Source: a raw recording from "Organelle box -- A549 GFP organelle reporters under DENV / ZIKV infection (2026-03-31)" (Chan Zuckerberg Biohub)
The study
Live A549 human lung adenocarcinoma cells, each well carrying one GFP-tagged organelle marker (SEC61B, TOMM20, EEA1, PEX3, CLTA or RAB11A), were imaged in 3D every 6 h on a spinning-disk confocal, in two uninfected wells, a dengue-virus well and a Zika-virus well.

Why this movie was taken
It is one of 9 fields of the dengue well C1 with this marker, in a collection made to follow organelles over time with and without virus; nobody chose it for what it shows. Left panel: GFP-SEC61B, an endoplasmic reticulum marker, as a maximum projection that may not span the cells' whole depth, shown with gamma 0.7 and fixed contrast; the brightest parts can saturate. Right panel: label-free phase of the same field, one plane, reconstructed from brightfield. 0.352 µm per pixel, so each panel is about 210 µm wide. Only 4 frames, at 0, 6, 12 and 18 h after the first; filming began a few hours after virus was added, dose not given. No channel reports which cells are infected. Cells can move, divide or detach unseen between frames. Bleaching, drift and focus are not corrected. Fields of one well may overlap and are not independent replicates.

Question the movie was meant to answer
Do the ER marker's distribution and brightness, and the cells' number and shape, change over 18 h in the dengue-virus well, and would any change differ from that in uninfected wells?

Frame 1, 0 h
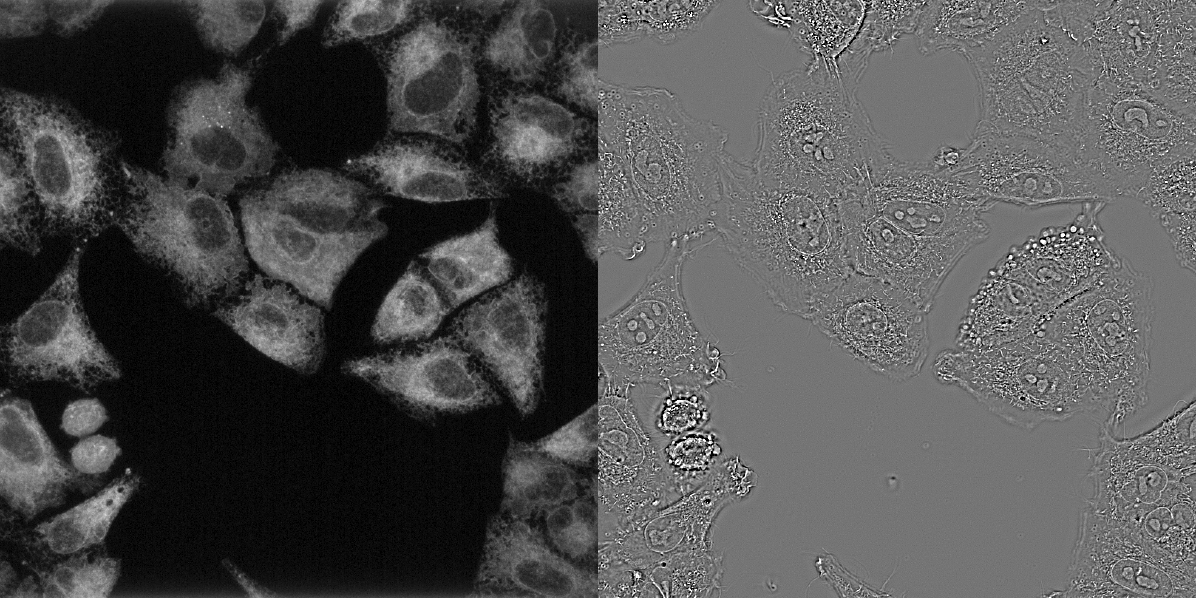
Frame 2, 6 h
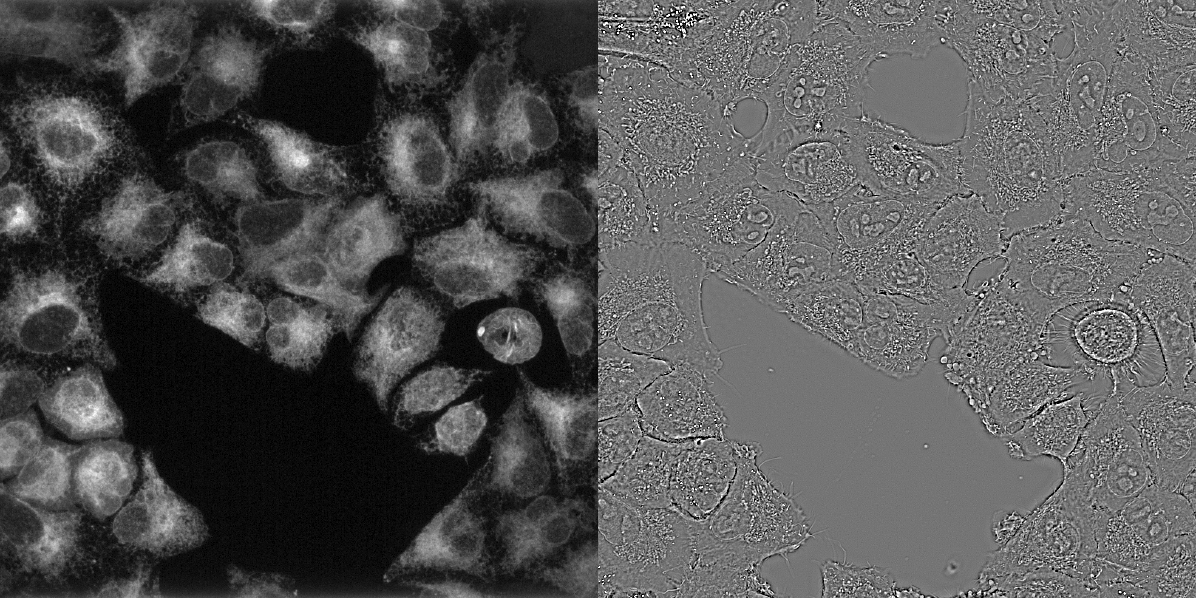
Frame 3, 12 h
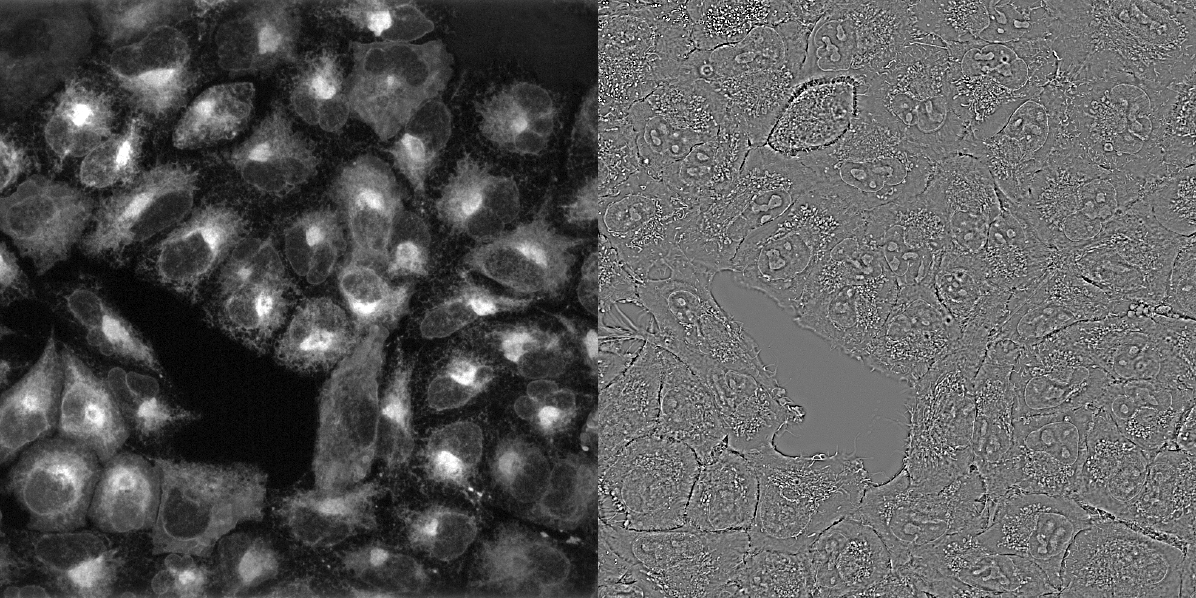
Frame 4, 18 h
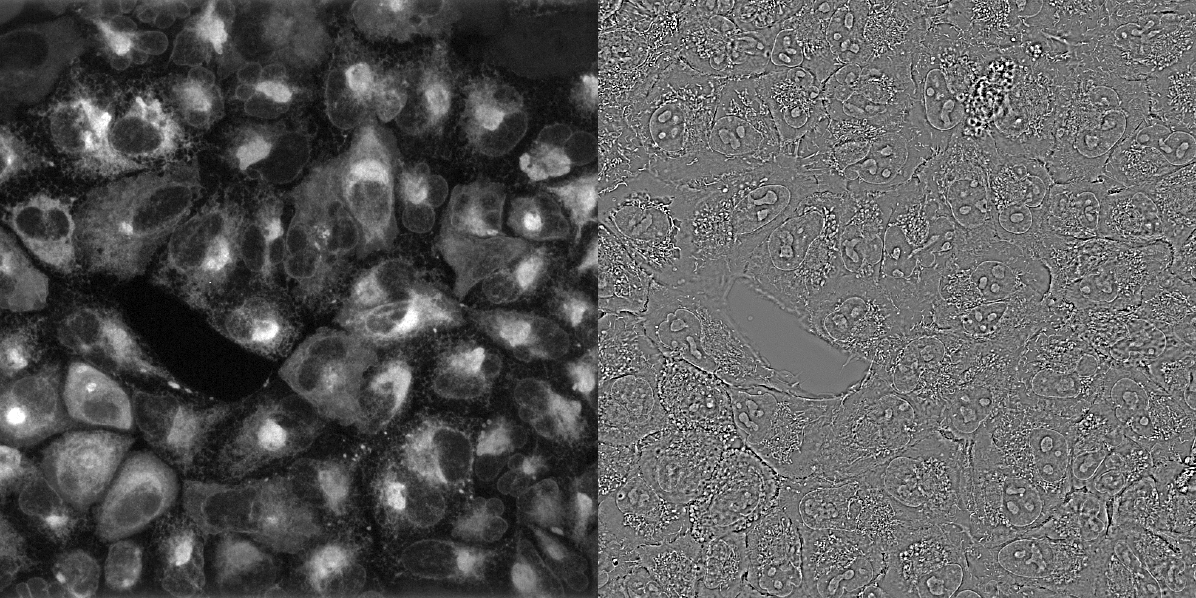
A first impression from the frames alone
Switch-like gathering of SEC61B-bearing ER into a juxtanuclear mass between 6 and 12 h, then a plateau. Seen: a few cells have a bright patch at 6 h, about three-quarters have one at 12 h, and the state holds at 18 h. The notes put the signal share in such patches at about 2, 8, 20 and 21%. The mass looks nearly as compact when first common as later, with few intermediates. Known: flaviviruses remodel perinuclear ER. Inference: each cell may cross a threshold and collapse its ER quickly, then hold it, instead of adding membrane steadily. The 6 h sampling hides the transition, and saturation could create part of the plateau. A Zika field behaves similarly and the uninfected fields do not, so the response goes with virus but is not dengue-specific.

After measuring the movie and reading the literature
Infected cells pull their ER beside the nucleus
In lung-cell wells given dengue or Zika virus, but hardly at all in untreated wells, the endoplasmic reticulum gathers into a compact clump beside the nucleus within about 12 hours; this is already known for these viruses, and snapshots six hours apart cannot tell whether each cell switches or changes gradually.

What cannot be tested comes first. No channel shows virus, each virus has one well, cells were not tracked, and 6 h gaps hide any single cell's transition. Cause and per-cell speed are therefore inferred.

What is seen is strong. The endoplasmic reticulum (ER), normally a net that is denser near the nucleus, becomes a compact clump beside the nucleus. Counting automatically detected ER peaks, roughly one per cell, compact masses go from 1 of 53 to 17 of 78, 80 of 99 and 66 of 107 in three dengue fields at 0, 6, 12 and 18 h. In one Zika field they go from 0 of 16 to 17 of 32. In two mock fields, one per well, they total 3 of 215 over all times (images). The first reader saw this correctly, including its link with virus rather than dengue alone.

Crowding, fixed-contrast display and saturation do not explain it: a mock field that filled as much did not change, and clipping is below 0.4% of foreground in the dengue frames. The maximum projection could distort mass size but would need to act only in virus wells to produce the masses.

The switch is undecided. A strict version, in which 6 h cells are a blend of 0 h and 12 h cells, misfits the pooled dengue data by contrast (p 0.009) and area (p<0.001). Yet several single fields and a third metric do not reject it, and leaving out one field can lift p above 0.05. A quick switch followed by maturation fits about as well as a graded shift, and the test would rarely detect it (13-28%). Intermediate contrasts do not help, since mock cells share that range. So neither 'few intermediates' nor 'graded' is shown.

The plateau holds for the share of signal in patches. Mass shape may still change: in pooled dengue fields strong masses widen from 54 to 70 um2 between 12 and 18 h, but this is significant alone only in the main field and absent in Zika.

Best explanation: virus-driven concentration of ER into perinuclear replication compartments. The dataset record reports no result and no paper was found. The nearest paper, PMC10754076, filmed this ER concentration live in Zika infection and states it for dengue. PMC9640912 shows rising perinuclear ER signal in live dengue-infected cells, and PMC7708840 shows the dense SEC61B region overlapping viral RNA in Zika infection. The phenomenon is known. What is left is a weak hint of late loosening, which tracked time-lapse with a viral marker could test.

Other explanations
1. Quick switch, then maturation. For: fits 6 h about as well as a graded shift, and the test has only 13-28% power against it. Against: nothing measured excludes it. About 40% as the time course.
2. Strict switch-and-hold. Against: pooled blend misfits by contrast and area. For: some fields and central share do not reject it. About 10%.
3. Marker, well or inoculum effect without replication (ER stress, aggregation). For: one well per virus, no inactivated-virus control. Against: same marker in mock; both virus wells respond. About 12%.
4. Crowding, rounding or the maximum projection. Taller cells can look brighter at the centre. Against: mock B4 fills as much (foreground 0.60 to 0.89) with compact masses in 3 or fewer of 123 peaks, and spread cells at the open edge carry masses. Projection could still distort mass area and hence the widening. About 5%.
5. Saturation, gamma, focus, bleaching or frame selection. Against: fixed contrast, small clipped fraction, sharp tubules and nuclear rims at 18 h, mocks unchanged, all four frames used. About 2%.

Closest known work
Nearest: PMC10754076 (opened in passages), Flavivirus Concentrates Host ER in Main Replication Compartments. Same: live ER marker concentrates into perinuclear masses; >80% of Zika cells by 32 hpi; text says dengue likewise (Figure S2B-E cited, not viewed). Mass-bearing cells rise rapidly from 16 hpi and individual area increases; clusters grow, merge and converge over about 16-28 hpi. Differs: HeLa Zika time-lapse and RR-mNeonGreen marker.
PMC9640912 (opened in passages): live dengue-infected U2OS cells every 20 min; perinuclear ER signal rises over 20 h, not in mock; protease reporter rises linearly. Differs: luminal KDEL marker, intensity not mass shape.
PMC7708840 (opened in passages): SEC61B-GFP in Zika-infected U87 cells, fixed at 48 h; dense crescent of central ER overlaps dsRNA. Differs: Zika, one time point.
PMC3366941 (opened in passages): early dengue ER rearrangement needs viral protein synthesis, not UPR. Differs: no per-cell mass time course in the passages read.
PMC11915877 (opened in passages): Japanese encephalitis virus concentrates ER perinuclearly, including in A549. Differs: virus.
Left as new: only SEC61B/A549 snapshots and an unreplicated hint of late widening.
Not opened: PMC8041242, PMC13577408, PMC10766649 (openings seen).

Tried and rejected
Claim that 6 h contrasts show over half intermediate cells: withdrawn, because the band overlaps mock and 0 h cells. Claim that the course is more likely graded than switch-like: narrowed, because an immature-switch model fits comparably. BIC/bimodality coefficient: no bimodality at 6 h, but a known 58/42 mixture was detected only 24% of the time, so not used. Central share: cannot separate models. First peak finder gave several peaks per cell; its 12 h main-field histogram looked two-humped, while the coarser finder's pooled 12 h data do not favour two groups; at 18 h BIC mildly does (difference 3.0). Per-cell tracking was not attempted across 6 h gaps.

